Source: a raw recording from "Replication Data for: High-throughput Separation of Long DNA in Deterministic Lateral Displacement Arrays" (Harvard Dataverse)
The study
The authors pump purified, dye-stained DNA of several lengths through PDMS micropillar arrays (deterministic lateral displacement) and record where across the channel it travels, varying flow speed, concentration and array design. There are no cells or enzymes; transport is passive.

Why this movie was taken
It is one of a pressure series on phage T4 DNA (166 kbp) comparing low and high concentration. It is listed as 23 µg/mL, in 0.26x TE with water as running buffer, but that concentration is uncertain because the raw signal is much weaker than in the rest of its series. Listed pressure is 500 mbar, mean speed in the gaps about 5800 µm/s. Single view of the array's outlet region; sample is fed in along one side, beside DNA-free buffer. Pillar pitch about 18 µm, gaps 2.8 µm, row shift 1/50. Flow runs bottom to top (inferred). Grey is widefield fluorescence of YOYO-stained DNA; pillars are unstained. 10x, 1.6 µm per pixel; 220 consecutive frames 101.7 ms apart, 100 ms exposure, from 48.84 to 71.12 s of a 120 s recording. Flow start time is unknown. At the listed speed DNA moves hundreds of µm per exposure, so it is motion-blurred and apparent pattern motion can be aliased. Contrast is fixed; brightness is not comparable between movies.

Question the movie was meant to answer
At this pressure, where across the array does the DNA lie near the outlet, and does its distribution change over time?

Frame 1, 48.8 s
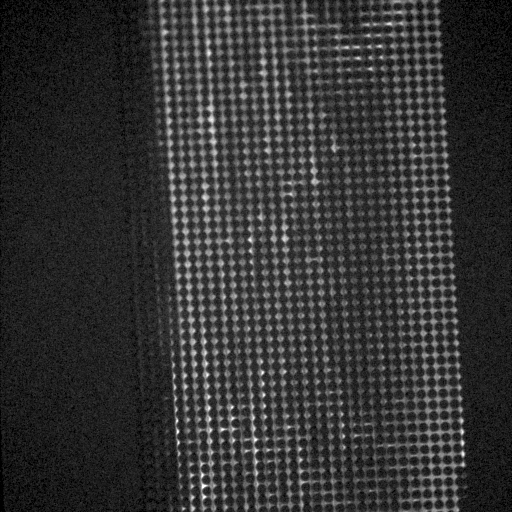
This is a purely physical system: long, flexible T4 DNA coils carried through a forest of PDMS pillars, with no cells or enzymes. Each row is offset by 1/50 of the pitch, so objects below a critical size should weave around the pillars with the stream, while larger ones are bumped along the tilted columns. The usual rigid-sphere formula (PMC7770818) puts that size near 0.6 µm, smaller than a relaxed T4 coil, so displacement is expected. At about 5800 µm/s, though, shear in the gaps should stretch the coils faster than they relax, making their effective size uncertain. Where DNA collects near the outlet, and whether that holds steady, is the test.

DNA fills most of the array: about 27 of its 30 lanes, from one edge of the pillars to within about three lanes of the opposite edge. Beyond both edges there are no pillars. With the inferred flow direction, the columns lean away from the DNA-filled edge, so that edge is probably the feed side and the DNA-poor margin the side toward which bumped coils move. The band is densest over its half facing that margin, poorer in a strip beyond mid-band, and moderately filled again at the feed-side wall. In patches upstream and downstream DNA bridges sideways between pillars, suggesting locally altered flow or stretched, interacting DNA, but one blurred 100 ms exposure cannot decide. With no inlet view, net displacement cannot be measured here.

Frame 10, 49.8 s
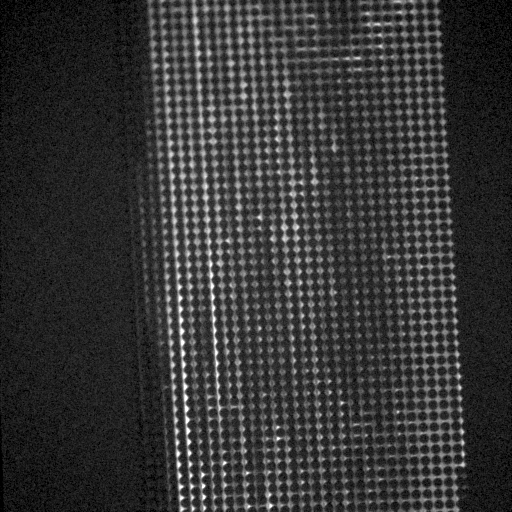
The DNA arrives as short, dense loads confined to single lanes, while keeping its overall place in the array: it still fills the wall-side band, but lanes beside and a few columns inside its buffer edge are briefly much richer. At 49.5 s one lane about five columns inside the border carries a dense load in the upstream third; the load is at mid-view by 49.6 s and near the outlet by 49.7 s, always in the same lane. By 49.8 s the dense streams lie in other lanes nearer the edge, and the border reaches about half to one column farther into the buffer along the upstream and middle parts. Each stream is thus a load carried through by the flow, about 16 rows per exposure, and not a standing enrichment. The loads probably reflect uneven supply or crowded, stretched coils being drawn into shared streamlines; elastic stress could do this, but the movie does not measure it.

Sideways bridges near the buffer edge upstream thin out as the streams strengthen, whereas the downstream patch toward the wall persists with changing strands, hinting at local recirculation or crossflow. A few spots stay fixed, probably DNA snagged on pillars. One second cannot separate a trend from fluctuation.

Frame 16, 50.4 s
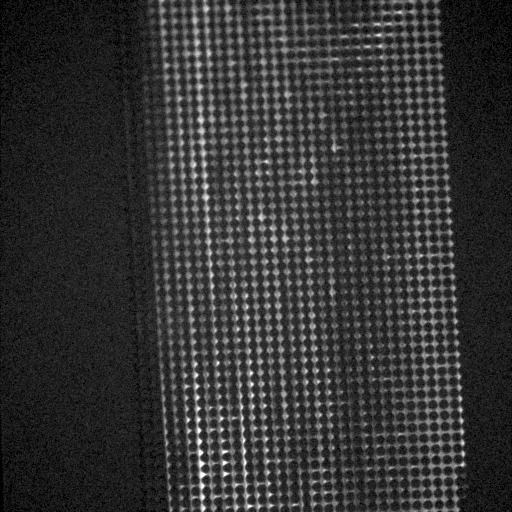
The DNA-rich streams remain transient, and the buffer-side border is unsteady. The enrichment near the edge stays strong until about 50.2 s, supplied by successive loads that choose different lanes. By 50.3-50.4 s the border lanes have weakened, and DNA is richer one to several lanes farther in, mainly in the upstream part. The border has drawn back about one column downstream but moved out about half a column upstream, so the edge now cuts across the tilted columns. The edge enrichment was therefore a fluctuation, not a trend.

Such changes fit fluctuations of the DNA-buffer interface being carried through, probably from uneven supply or elastic stress in crowded, stretched coils. Because the fluid needs about three exposures to cross the view, loads can be followed from upstream to downstream, although their lateral origin lies outside it. Wall-side lanes stay comparatively even, the downstream bridges persist with shifting strands, and bridges reappear upstream near the edge. The unmoving spot in mid-band still suggests snagged DNA.

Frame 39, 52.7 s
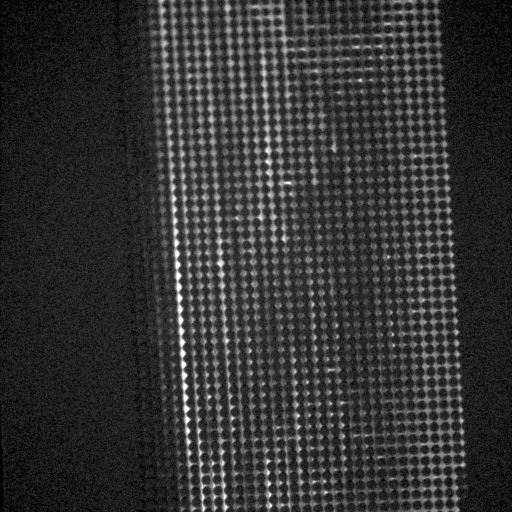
The DNA-buffer boundary keeps fluctuating, and DNA repeatedly concentrates in the few lanes beside it. One or two dense streams formed there by 50.8-51.2 s, weakened by 51.9 s as DNA spread over more lanes, and returned by 52.3 s; at 52.7 s one border lane carries a very rich stream through much of the upstream half. Each stream is transient, but the border region is a recurrent site. Upstream, the well-filled band now ends about one column farther from the buffer, with only weak DNA outside it.

The columns lean toward this border, so bumped coils should gather here; sideways pushing of crowded, stretched coils or uneven supply could also contribute. A pulse of the whole feed is less likely, because the wall-side lanes stay even, beside a persistently poorer strip. The downstream bridges remain in place although their strands change, which favours a local cause there, such as snagged DNA, partial clogging or altered pillars, over a passing packet. Overall DNA placement is stable; lane-by-lane loading is not.

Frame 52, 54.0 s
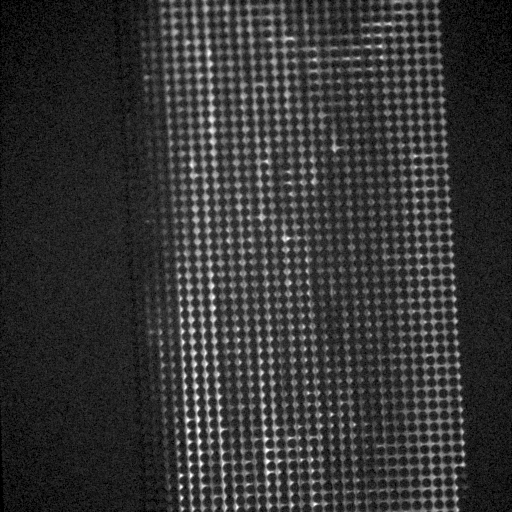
The DNA beside the buffer goes from one concentrated stream to several moderately rich lanes, without any lasting change in where the band lies. The very dense border load has passed on to the outlet end by 52.9 s and is gone by 53.0 s. Shorter-lived rich lanes follow at 53.3 and 53.6 s, the latter a little farther inside, and by 54.0 s about four lanes share the load upstream. The well-filled band regains about one column near the upstream end, while farther downstream its outer lanes weaken. This again fits a fluctuating interface carried through the array, with uneven supply or elastic crossflow still unresolved.

In mid-band, DNA repeatedly brightens at the same few pillars, and some of these spots lead into a streak on the downstream side only. That suggests strands snagged there and pulled out by the flow, supporting the inferred flow direction. The downstream bridges and even wall-side lanes persist, so local structure is steadier than lane loading.

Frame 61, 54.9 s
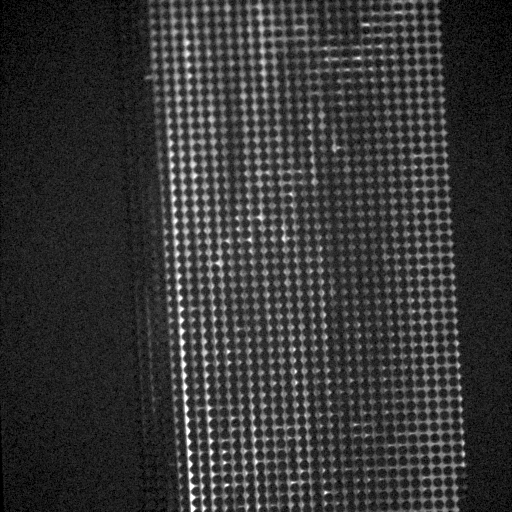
DNA near the buffer keeps regrouping into short-lived streams, ending with a very dense one beside the border. The several moderately rich lanes give way at 54.2 s to one dense load about three lanes inside the border, which reaches the outlet part by 54.4 s. Another follows it in the same lane; at 54.7 s rich streams run inside the band, one of them about ten lanes deep, before the border stream forms by 54.9 s. This weakens the idea that concentration is specific to the DNA-buffer interface: the edge is favoured, but DNA can also gather inside. Elastic crossflow or uneven supply could do both.

The load of 54.2 s stays in one tilted lane for about 35 rows. Weaving coils slip back one column every 50 rows, so over that distance most of a weaving load should have appeared in the next lane; none is seen. That favours bumping along the columns, unless the local flow itself follows them. The band gains about half a column downstream, while its outer upstream lanes weaken. The downstream bridges, a snagged spot and the even wall-side lanes persist, so overall placement remains stable.

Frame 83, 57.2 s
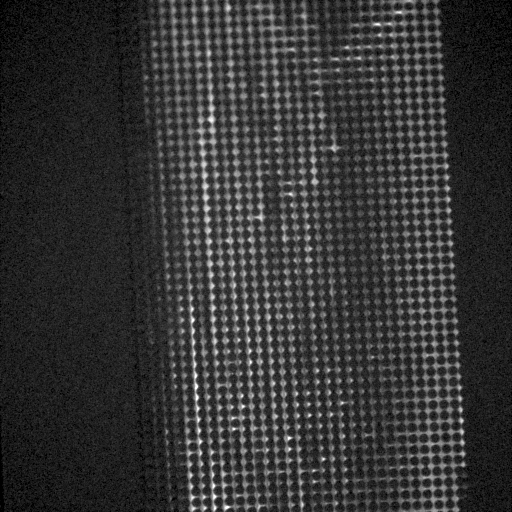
The edge-rich state builds, dissolves, and gives way to concentration deeper in the band. DNA spreads from one dense border lane into two or three by 55.4 s. Two rich lanes are still there at 56.1 s, perhaps with gaps in between. By 56.5 s the downstream part of this enrichment has weakened, and by 56.8 s DNA is shared fairly evenly among many lanes. At 57.2 s a new stream runs about three lanes farther inside, with a shorter one beside it upstream, while the outermost lanes are poorer and the buffer border is more graded.

That an episode spans several fluid crossings suggests repeated loading of the same few lanes, set by supply or crossflow upstream, more than single passing packets. The inner stream seems to step one lane toward the wall downstream, as weaving would, but one exposure earlier these were already two loads in adjacent lanes, and each has advanced about 16 rows in its own lane. They are therefore separate loads, and lane-keeping again favours bumping.

The snagged spots, downstream bridges and even wall-side lanes persist, so the band keeps its place.

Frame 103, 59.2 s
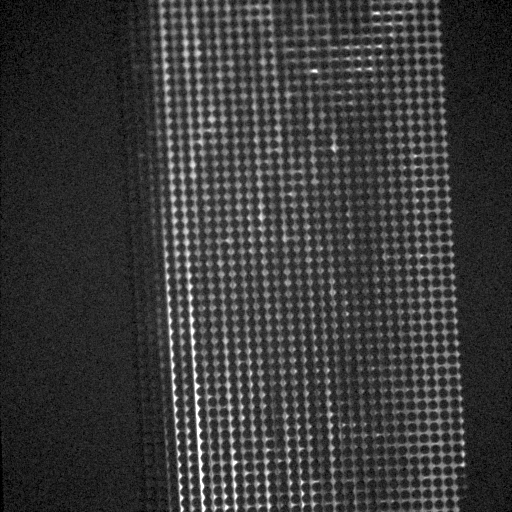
The DNA passes through another cycle of regrouping, from inside the band back to its buffer side, so the inward concentration at 57.2 s was not a lasting shift. A stream near the edge is followed at 57.9 s by dense lanes deeper in. At 58.3 s a rich load enters upstream about seven lanes inside the border, with another following at 58.4 s two lanes nearer the edge; they reach the outlet part at 58.5 and 58.6 s, each still in its own lane. Both are thus rich packets being carried through at about 16 rows per exposure. One edge lane dominates by 58.9 s, and two by 59.2 s.

These two streams have a poorer lane between them, so DNA is not simply piling up against one boundary; crowded coils may be drawn into alternate lanes, or supply may arrive already uneven. The border sharpens, and upstream the well-filled band regains about one column.

The snagged spots, even wall-side lanes and downstream bridges persist, the last with new strands. Placement remains stable while loading fluctuates; elastic crossflow and uneven supply remain unresolved.

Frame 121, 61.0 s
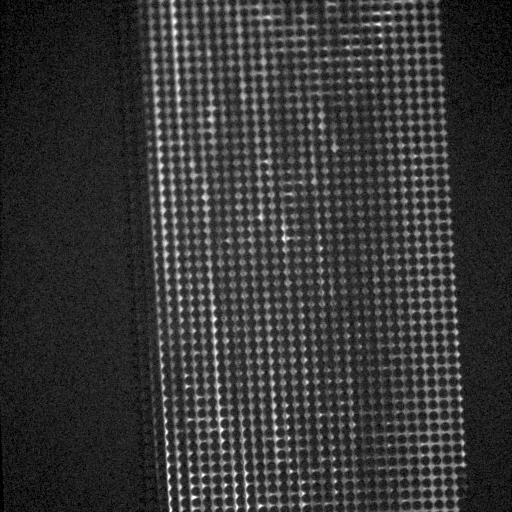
The DNA regroups again, and by 61.0 s its buffer-side border has moved out about one column along nearly the whole view. The paired streams become a single dense lane upstream at 59.8 s. At 60.1 s two dense lanes run near the border and another runs about five lanes deeper, while the outermost lanes hold only thin, weak DNA. One stream near the edge dominates again at 60.4 s. By 61.0 s the outer lanes have filled, and the remaining rich lanes are less dense and spaced apart.

The thinly filled border lanes thus lose and regain DNA as the streams regroup, as expected if crossflow sways the interface, though uneven supply remains possible. The separated streams again argue against piling up at one boundary only.

Bridges reappear among the near-edge lanes upstream, and the downstream patch now reaches farther toward mid-band. The snagged spot and even wall-side lanes persist. A one-column shift is within earlier fluctuations, so this is not yet a drift.

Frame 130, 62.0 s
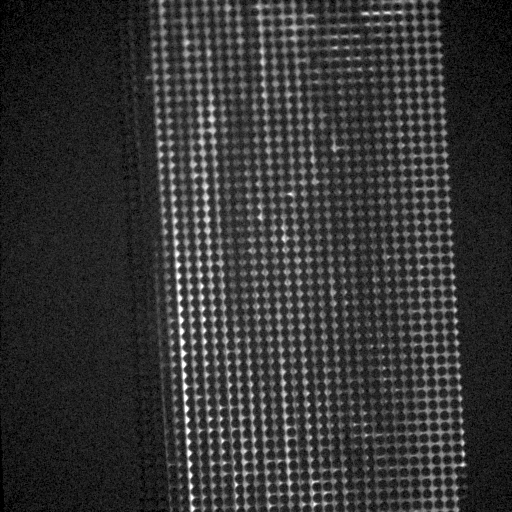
The DNA border swings back toward the wall, so the outward shift at 61.0 s was another fluctuation rather than a drift. By 61.3 s the outer lanes have thinned at the upstream end while those downstream are still filled. The retreat then reaches farther downstream, leaving the well-filled band about one and a half columns narrower upstream and about half a column narrower near the outlet at 62.0 s, with only faint DNA outside it.

A dense stream forms in the new border lane and extends in the same order: only the first rows at 61.3 s, about twenty rows at 61.4 s, past mid-view at 61.5 s and the outlet end by 61.6 s, roughly 16 rows per exposure. Further loads then follow in the same lane until 62.0 s. This supports the inferred flow direction and a disturbance entering from upstream; its speed, near 2.9 mm/s, suits fluid that slows between the narrow gaps. Uneven supply or elastic crossflow could both start it. Two deeper lanes are also rich at 61.9 s, before one border stream dominates upstream.

Near-edge bridges largely disappear, whereas the snagged spots, downstream bridges and even wall-side lanes persist.

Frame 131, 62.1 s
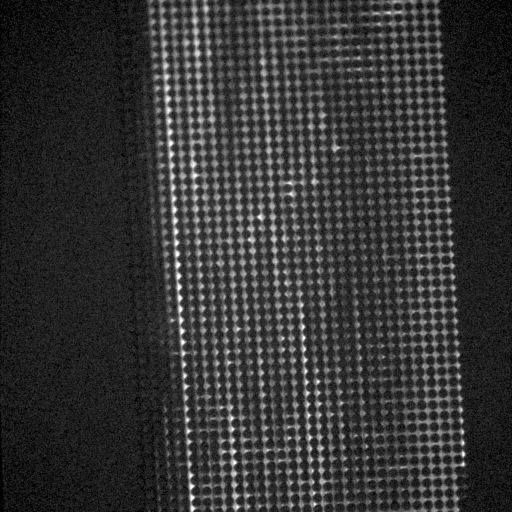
The border stream now spans nearly the whole view, fed by successive loads in the lane filled since 61.3 s. It stays in one tilted lane for about 40 rows, while the lanes just inside it thin in mid-view but remain rich near the outlet end, as if an earlier, broader load were washing out. The lane outside it has nearly emptied in the upstream half, so the border there is the stream itself. At the upstream end, faint DNA reappears in the outermost lanes.

A second dense stream has appeared roughly eleven lanes deeper, running over about the first twenty rows. Loads here advance about 16 rows per exposure, so this is probably a packet's leading end entering. Such a deep stream again shows that concentration is not confined to the interface; uneven supply or elastic crossflow could make both.

Near-edge bridges return upstream, while snagged spots, downstream bridges and even wall-side lanes persist.

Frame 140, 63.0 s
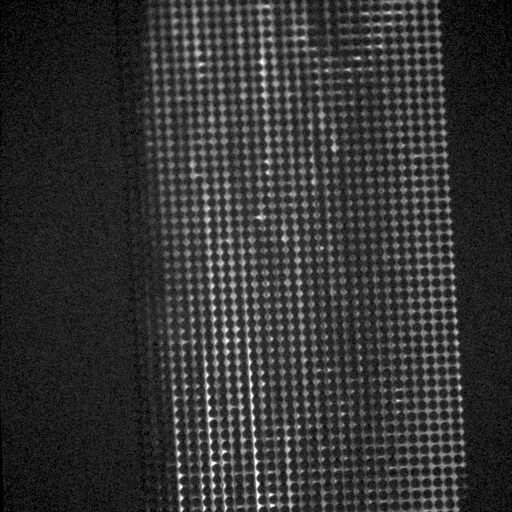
The DNA leaves its single border stream and regroups into several separated streams, while upstream the border swings back toward the buffer. At 62.3 s the border lane is dense mainly upstream, beside a second rich lane about three lanes deeper. Both extend farther downstream at 62.4 s, then the deeper lanes dominate by 62.5-62.7 s, and by 63.0 s dense streams run upstream at the border and about three and seven lanes inside it. The well-filled band has regained about one column in the upstream third, but in mid-view its outer lanes have thinned.

The deep stream of 62.1 s was a short packet: it lies in mid-view at 62.2 s and in the outlet part at 62.3 s, still in its own lane. Several streams side by side again argue against accumulation at the interface alone; uneven supply or elastic crossflow could split the load this way.

The downstream bridges rearrange around a DNA-poor pocket, probably locally disturbed flow. Snagged spots and even wall-side lanes persist, so overall placement holds.

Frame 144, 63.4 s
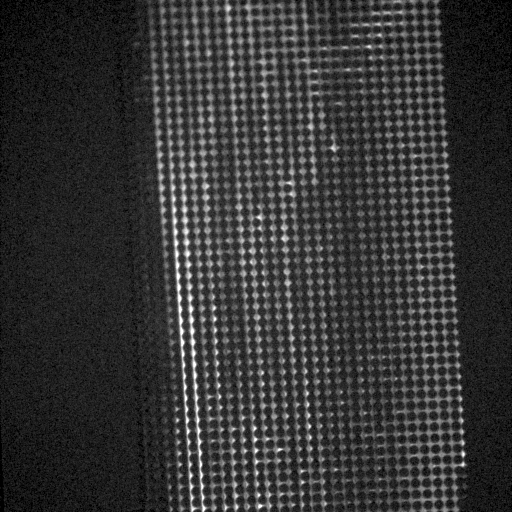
The DNA shifts from several separated streams to two adjacent dense ones beside the buffer. The deeper streams fade after 63.1 s. Two border-side lanes are dense in about the upstream third at 63.3 s, and the enrichment reaches well past mid-view by 63.4 s, restoring the thinned outer lanes there. Meanwhile, the lane just outside them has weakened upstream, moving the well-filled border back by up to half a column there, while the downstream border sharpens.

The advance is roughly 15 rows in one exposure, again upstream to downstream. This suits a rich load carried in by the flow, because fluid slows in the wider spaces between rows. These lanes adjoin without a poorer lane between, so alternate-lane spacing is not a rule; elastic crossflow and uneven supply both remain open.

The DNA-poor pocket partly refills while bridges around it persist, favouring a fixed local disturbance. Snagged spots and even wall-side lanes are unchanged.

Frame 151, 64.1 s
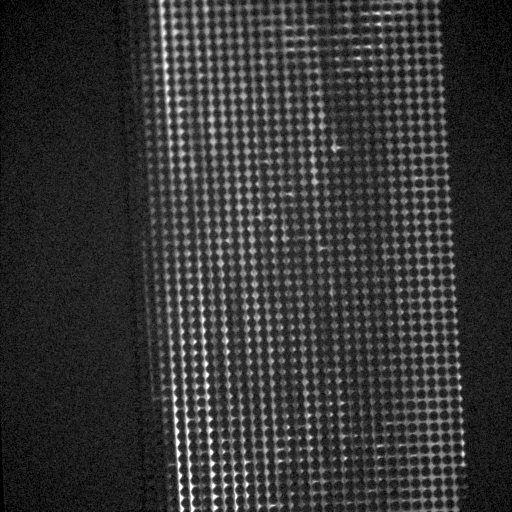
The DNA passes through a complete edge-rich episode, and the end of that load can now be followed through the array. The two dense lanes beside the buffer reach the outlet end by 63.5 s and persist until one dominates at 63.9 s. The stream then breaks up from its upstream end: DNA is shared among several lanes in about the upstream third at 64.0 s, and by 64.1 s a dense stream remains only near the outlet end. This trailing end moves downstream by roughly 15-20 rows in one exposure, close to the earlier leading end. Front and tail thus travel alike, as a disturbance carried in by the flow should.

Behind it, DNA forms separated rich lanes upstream, and weak DNA spreads one to two columns into the buffer. Crossflow splitting the load or uneven supply could do this.

One snagged strand again trails downstream at 63.5 s. The downstream bridges and even wall-side lanes persist, so placement holds.

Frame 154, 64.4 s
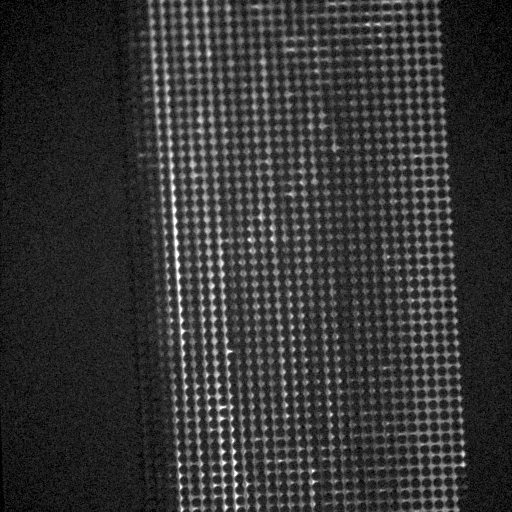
The DNA loads a new edge stream and sheds it again within about 0.3 s, in the same upstream-to-downstream order as before. The old stream has left the outlet end by 64.2 s, when the separated rich lanes seen upstream reach about mid-view, two of them adjacent at the border. Both continue toward the outlet at 64.3 s, while only the inner one stays dense at the upstream end. By 64.4 s its densest stretch is confined to mid-view, and lanes about four deeper are rich from the upstream end to mid-view.

The trailing end and the deeper load each advance roughly 16 rows per exposure, matching earlier estimates and supporting carried-in disturbances. The load's lateral position therefore changes along the flow: the border draws back about half a column in mid-view and gains slightly near the outlet. Elastic crossflow or uneven supply could produce this.

Downstream bridges rearrange but persist, one snagged spot briefly dims, and wall-side lanes stay even.

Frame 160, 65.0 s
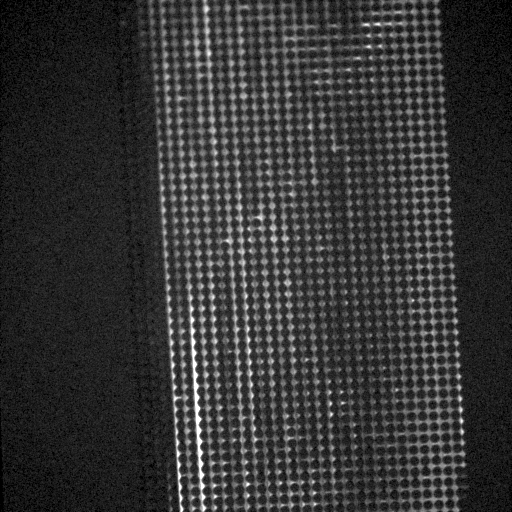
The DNA passes through in successive loads, each in a different set of lanes and in the same upstream-to-downstream order. The old edge stream lies near the outlet at 64.5 s and is gone by 64.6 s, while the deeper load behind it reaches the outlet end by 64.7 s. A new stream, about five lanes inside the border, enters upstream at 64.7 s and can be followed along one tilted lane until 65.0 s, again roughly 15 rows per exposure. By then a very dense stream two lanes inside the border fills the upstream half.

Each load keeps its lane through the view, so lane choice is set mainly upstream, by uneven supply or elastic crossflow, rather than by sorting here. Keeping a tilted column for 35 rows or more is also what bumped, rather than weaving, coils should do.

The border barely moves upstream and in mid-view but grows weaker near the outlet. Downstream bridges become more extensive around the DNA-poor pocket; snagged spots and even wall-side lanes persist.

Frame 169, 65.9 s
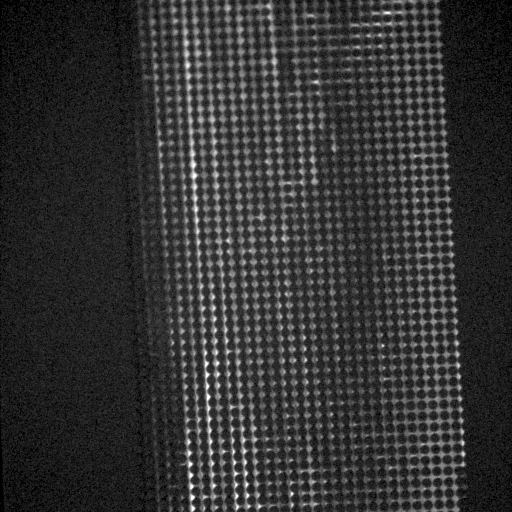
The DNA delivers its dense load to the outlet and is then resupplied across several lanes, while the edge of the band sways toward the wall upstream. The stream two lanes inside the border advances about 16 rows by 65.1 s, keeping its lane; its upstream end already frays into several rich lanes with sideways bridges. By 65.3 s little of it remains. Moderately rich lanes alternate until a new stream enters upstream around 65.7 s, one lane deeper, and by 65.9 s the same lane is rich over most of the view, probably the same load.

Upstream, the well-filled border has withdrawn about one column, yet weak DNA spreads two columns outside it, and the outer lanes fill near the outlet. This graded edge suits a swaying interface more than sharp sorting, though uneven supply remains possible.

Streaks trailing downstream from fixed points in mid-band again indicate snagged strands. The downstream bridges become less extensive, while wall-side lanes stay even.

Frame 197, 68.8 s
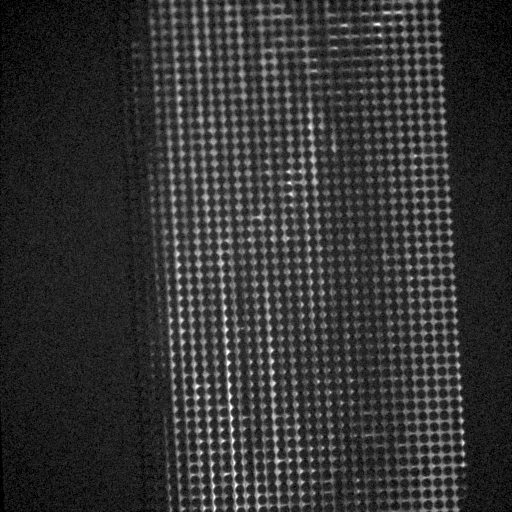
The DNA goes on arriving as separate loads that choose different lanes, and over this interval the border lanes are less enriched and loads appear deeper in the band, without displacing it. Near-border lanes are rich upstream at 66.4 s. By 66.8 s there is a dense border stream, with others about three to five and ten lanes inside. DNA is shared more evenly at 67.4 s, a border stream returns downstream at 67.9 s, and by 68.8 s the richest upstream streams lie about five and nine lanes inside. A load crosses the view in about 0.3 s, so these are different loads; uneven supply or elastic crossflow could choose their lanes.

The well-filled border moves out about one column upstream but back about half a column near the outlet, within earlier swings.

The mid-band streak now also continues upstream of its usual sharp end, so a passing stream probably adds to the snagged DNA there. Nearby bridges strengthen, and the downstream patch reaches farther toward mid-band. Wall-side lanes stay even.

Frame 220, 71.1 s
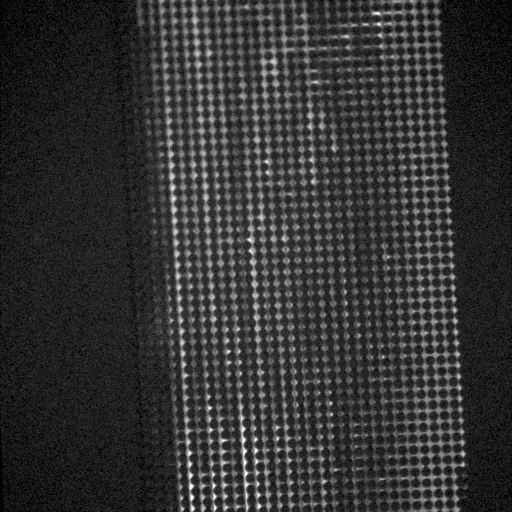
The DNA completes further rounds of regrouping and ends with its border nearly where it was: by 71.1 s the well-filled band is under half a column narrower upstream and slightly wider near the outlet than at 68.8 s. Near-border lanes are dense at 69.2 s, and a stream about ten lanes deep joins them upstream at 69.6 s. At 70.0 s a thin DNA lane runs outside the border beyond a poorer one. Two adjacent border lanes dominate at 70.7 s, then one moderate border stream remains, with others about five and seven lanes inside.

The snagged spots, outlet-side bridges and even wall-side lanes persist. Over these 22 s, DNA keeps a stable band with a border swinging about one column either side of its mean, while loads come and go lane by lane, each staying in its tilted lane through the view. In other work, DNA well above its overlap concentration forms elastic waves in fast pillar flows (PMC10893274), and such waves have both helped and harmed sorting in displacement arrays (PMC10603618). Elastic stress may contribute here, but no regular wave is seen, and uneven supply and the uncertain concentration leave the cause unproven; net displacement remains unmeasured without an inlet view.

